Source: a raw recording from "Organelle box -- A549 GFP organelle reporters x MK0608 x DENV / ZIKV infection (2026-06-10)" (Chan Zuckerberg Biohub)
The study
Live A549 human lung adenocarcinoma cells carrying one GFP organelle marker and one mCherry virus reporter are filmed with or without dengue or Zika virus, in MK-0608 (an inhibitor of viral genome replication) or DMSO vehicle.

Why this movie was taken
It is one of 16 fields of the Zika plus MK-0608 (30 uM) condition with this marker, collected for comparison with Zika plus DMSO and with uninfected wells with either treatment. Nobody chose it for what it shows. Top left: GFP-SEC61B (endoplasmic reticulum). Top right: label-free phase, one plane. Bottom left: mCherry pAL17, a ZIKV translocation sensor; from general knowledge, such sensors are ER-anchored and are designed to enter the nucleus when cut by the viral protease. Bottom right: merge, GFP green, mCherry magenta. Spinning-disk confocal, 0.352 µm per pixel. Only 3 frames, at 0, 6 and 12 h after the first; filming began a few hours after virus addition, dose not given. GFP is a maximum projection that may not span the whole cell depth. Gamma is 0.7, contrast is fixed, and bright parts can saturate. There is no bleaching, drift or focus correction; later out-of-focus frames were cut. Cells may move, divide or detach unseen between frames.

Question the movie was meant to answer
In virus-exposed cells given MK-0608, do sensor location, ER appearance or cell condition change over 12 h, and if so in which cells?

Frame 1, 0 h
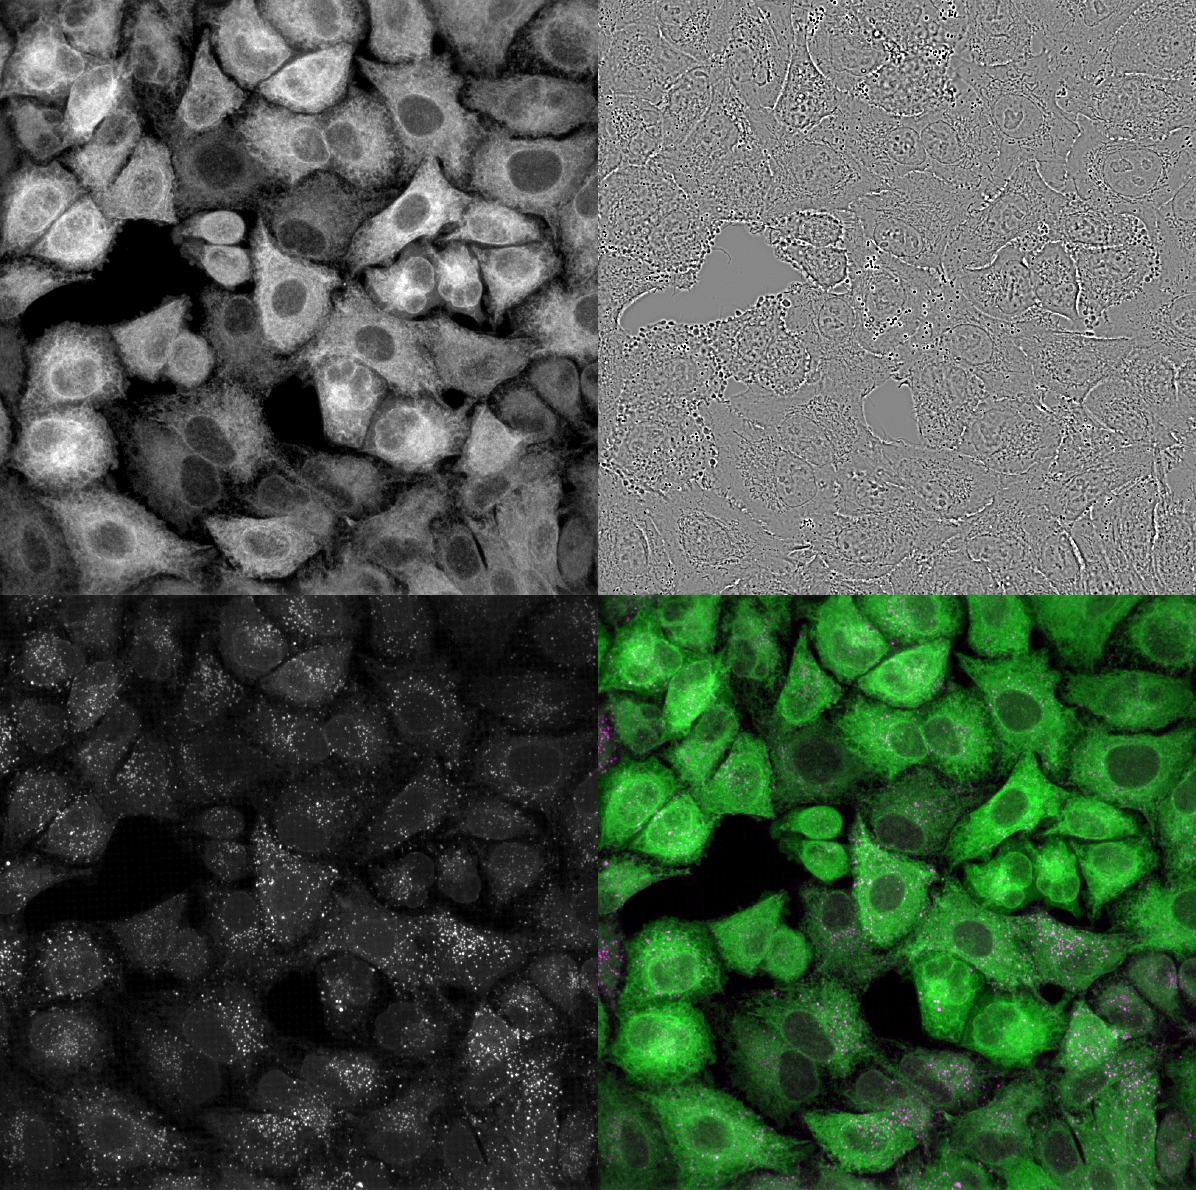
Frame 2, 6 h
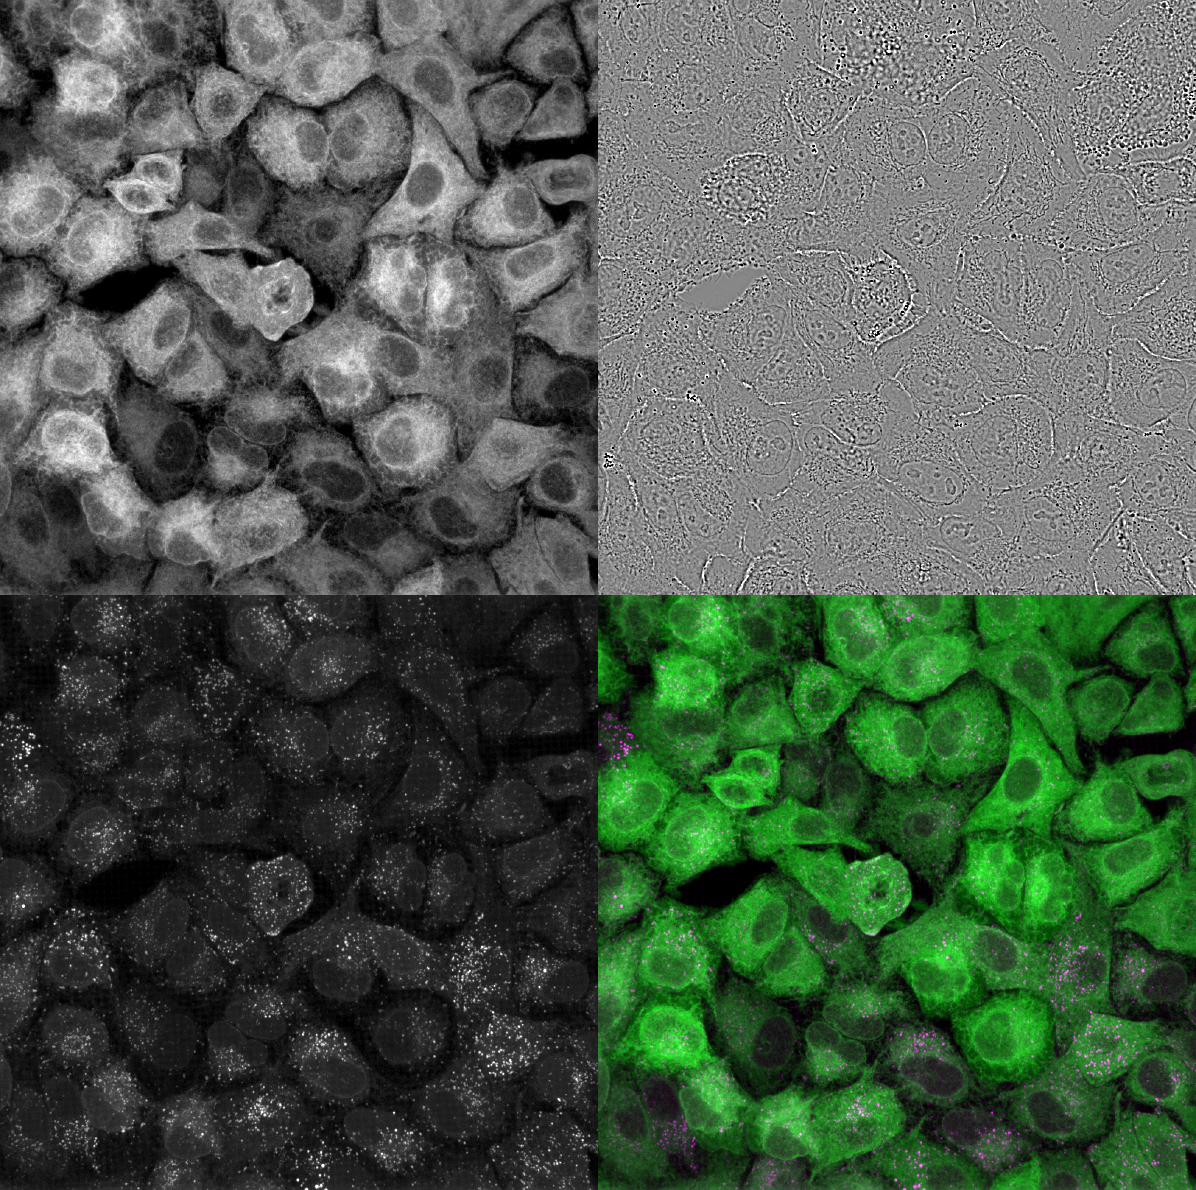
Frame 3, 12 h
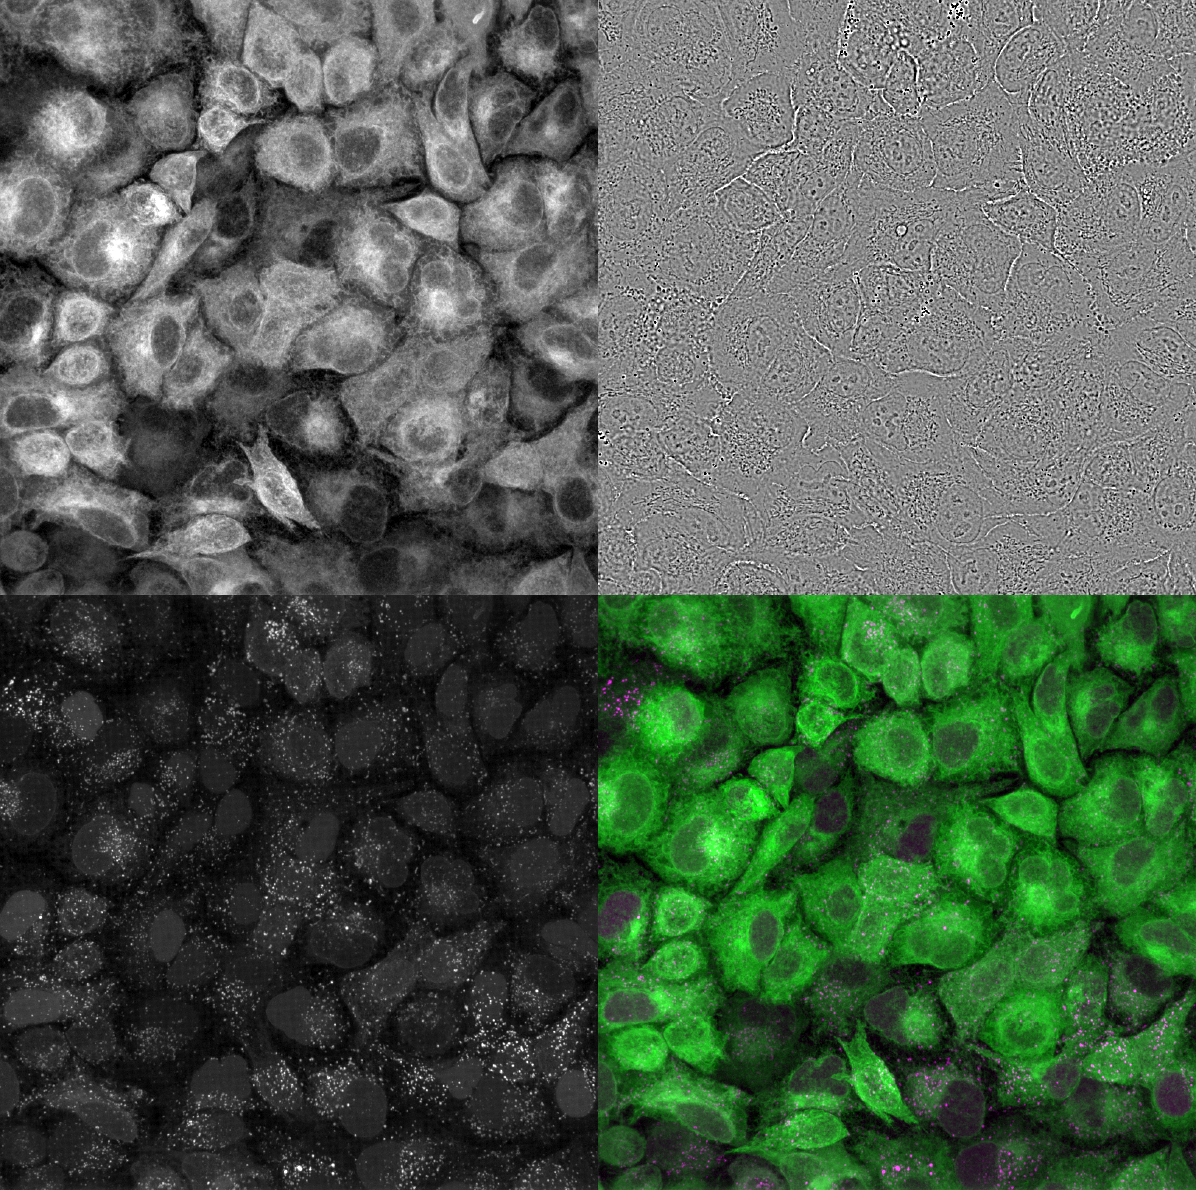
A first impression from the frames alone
The protease sensor enters many nuclei between 6 and 12 h despite the polymerase inhibitor. Seen: smooth nuclear mCherry is absent or marginal at 0 and 6 h, but about twenty nuclei stand above their cytoplasm at 12 h. Known: MK-0608 should block RNA copying but not translation of genomes that have entered. Inference: the delayed, weak wave means either that protease from incoming genomes slowly builds up cleaved product, or that polymerase block is incomplete. The earlier comparison with vehicle and uninfected fields supports a delay caused by the drug and a viral origin. If first-round protease suffices, the sensor reports translation as well as replication.

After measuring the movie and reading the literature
Zika sensor enters nuclei late despite drug
In one well of Zika-exposed cells given a drug meant to stop the virus copying its genome, a red sensor of a viral enzyme still moved into many nuclei, later and more weakly than in the one untreated infected field compared and not in two uninfected fields; whether virus is slipping past the drug or being read without copying was not tested.

What cannot be settled comes first. There is no viral RNA measurement, polymerase-dead genome, protease inhibitor or second drug well here, so the cause of the signal is untested, and so is the claim that the sensor reports translation as well as replication.

What is seen is clear. The sensor is made on the endoplasmic reticulum (ER) and, by design, enters the nucleus when cut by Zika protease. In the main field nuclei with more than twice the surrounding signal number 1/33, 1/34 and 15/54 at 0, 6 and 12 h, against 1/66 in uninfected fields at 12 h. The top 16 candidates all look like filled nuclei, most of the next eight too, so the first reader's 'about twenty' stands; the left and lower preference does not. A segmentation blind to the sensor agrees for this field (0/59, 0/76, 4/59) but misses the 12 h signal in the two other drug fields and much of the vehicle wave.

The shift recurs in both other drug-treated infected fields, 37/63 and 19/48 nuclei at 18 h, though one is barely positive at 12 h (4/39). It is absent in two uninfected fields, including one with drug. The vehicle field shifts earlier and further: 10/41 at 6 h, 38/52 at 12 h. The signal therefore depends on virus exposure, and goes with a lag of about one frame under drug. With one well per condition, unequal virus input could also give that lag. Maximum projection can blur the ratio, but the uninfected fields, imaged alike, show no wave.

For cause, I favour incomplete block with delayed replication (about 65%). One drug field gains compact ER masses beside nuclei, as the vehicle field does, and such clusters hold Zika replication proteins (PMC10754076). Published EC50s for this compound, 1.3-20 uM, and only a 1.7 log RNA drop at 22 uM make leakage at 30 uM plausible (PMC4862633). Evidence against: 11 uM almost abolished antigen there; ER masses exceed uninfected counts in only 1 of 3 drug fields, not in the main one; vehicle had 12 masses before its wave; and cell by cell the link is weak. Growth from 12 to 18 h fits amplification or steady accumulation alike. First-round translation alone remains possible (about 15%).

The nearest paper I opened is PMC4862633, with bulk inhibition by this drug; PMC9640912 describes a similar reporter without it in the passages read. New here is only the live timing in three fields of one well. It is a sound, largely expected result.

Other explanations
1. First-round protease: incoming genomes alone slowly build up cleaved sensor (about 17%). For: weak, late signal; the drug spares translation; in the main movie at 12 h ER masses (10) are not above uninfected (1-11). Against: vehicle-like ER masses later in D4_4. Not excluded.

2. Unequal virus input or cell density between the single drug well and single vehicle well, drug doing little (about 10%). For: only one well each; the main field looks denser. Against: nothing measured here. This bears on the delay, not on viral origin.

3. Late drug addition or drug decay, with full block at first (about 5%). Timing and stability are not in the record.

4. Drug, time, focus, bleaching or division moving the sensor without virus (about 1%). Against: uninfected N/C >2 in 11/258 objects with no rise; the drug-treated uninfected field alone 4/130.

5. Leakage into nuclei of dying cells (about 2%). Against: the first 16 filled nuclei in main have smooth outlines, and most show a GFP-dark nucleus with an ER rim. No death marker exists.

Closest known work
Nearest: PMC4862633 (opened): 7DMA (MK-0608) against ZIKV in Vero cells and mice. Same: compound, virus, dose-dependent partial inhibition, delayed disease in mice. Differs: bulk endpoints, no protease sensor, no live single-cell images, no A549.

PMC9640912 (opened): ER-anchored NLS reporter cut by flavivirus protease. Same: nuclear entry from about 8 h after DENV infection, increasing with time; cut by ZIKV protease. Differs: transfected reporter; no polymerase inhibitor in the passages read.

PMC10754076 (opened): ZIKV gathers ER into perinuclear compartments in step with viral RNA from about 16 hpi. Same: ER masses. Differs: no nuclear sensor or nucleoside inhibitor in the passages read.

PMC5697845 (not opened; abstract only): DENV protease sensor driving nuclear Cre.

Left as new: live sensor timing under MK-0608 in A549, three fields of one well. Searches in checks found no matching report, in titles and abstracts of open papers only.

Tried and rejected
- First segmentation counted puncta clusters as nuclei; replaced by puncta suppression with GFP-dark and smoothness tests, then the top 24 objects audited.
- GFP-only segmentation: confirms main at 12 h but misses D4_4 and D4_9 at 12 h and most of the vehicle wave.
- Left/lower clustering in main: rejected. Clustering in D4_4 at 18 h (0.32, p=0.006), D4_9 at 18 h (0.38, p=0.011) and vehicle at 6 h (0.38, p=0.017), absent in D4_4 at 12 h (0.19, p=0.15); sister cells or local dose could cause it.
- ER masses to separate replication from translation: above uninfected counts in 1 of 3 drug fields; some uninfected cells also have bright perinuclear ER, and D4_9 shows only a few.
- 'The wave accelerates, so it amplifies' was dropped: two intervals cannot show it.
- Folder 'other10' was not a movie I opened; not used.

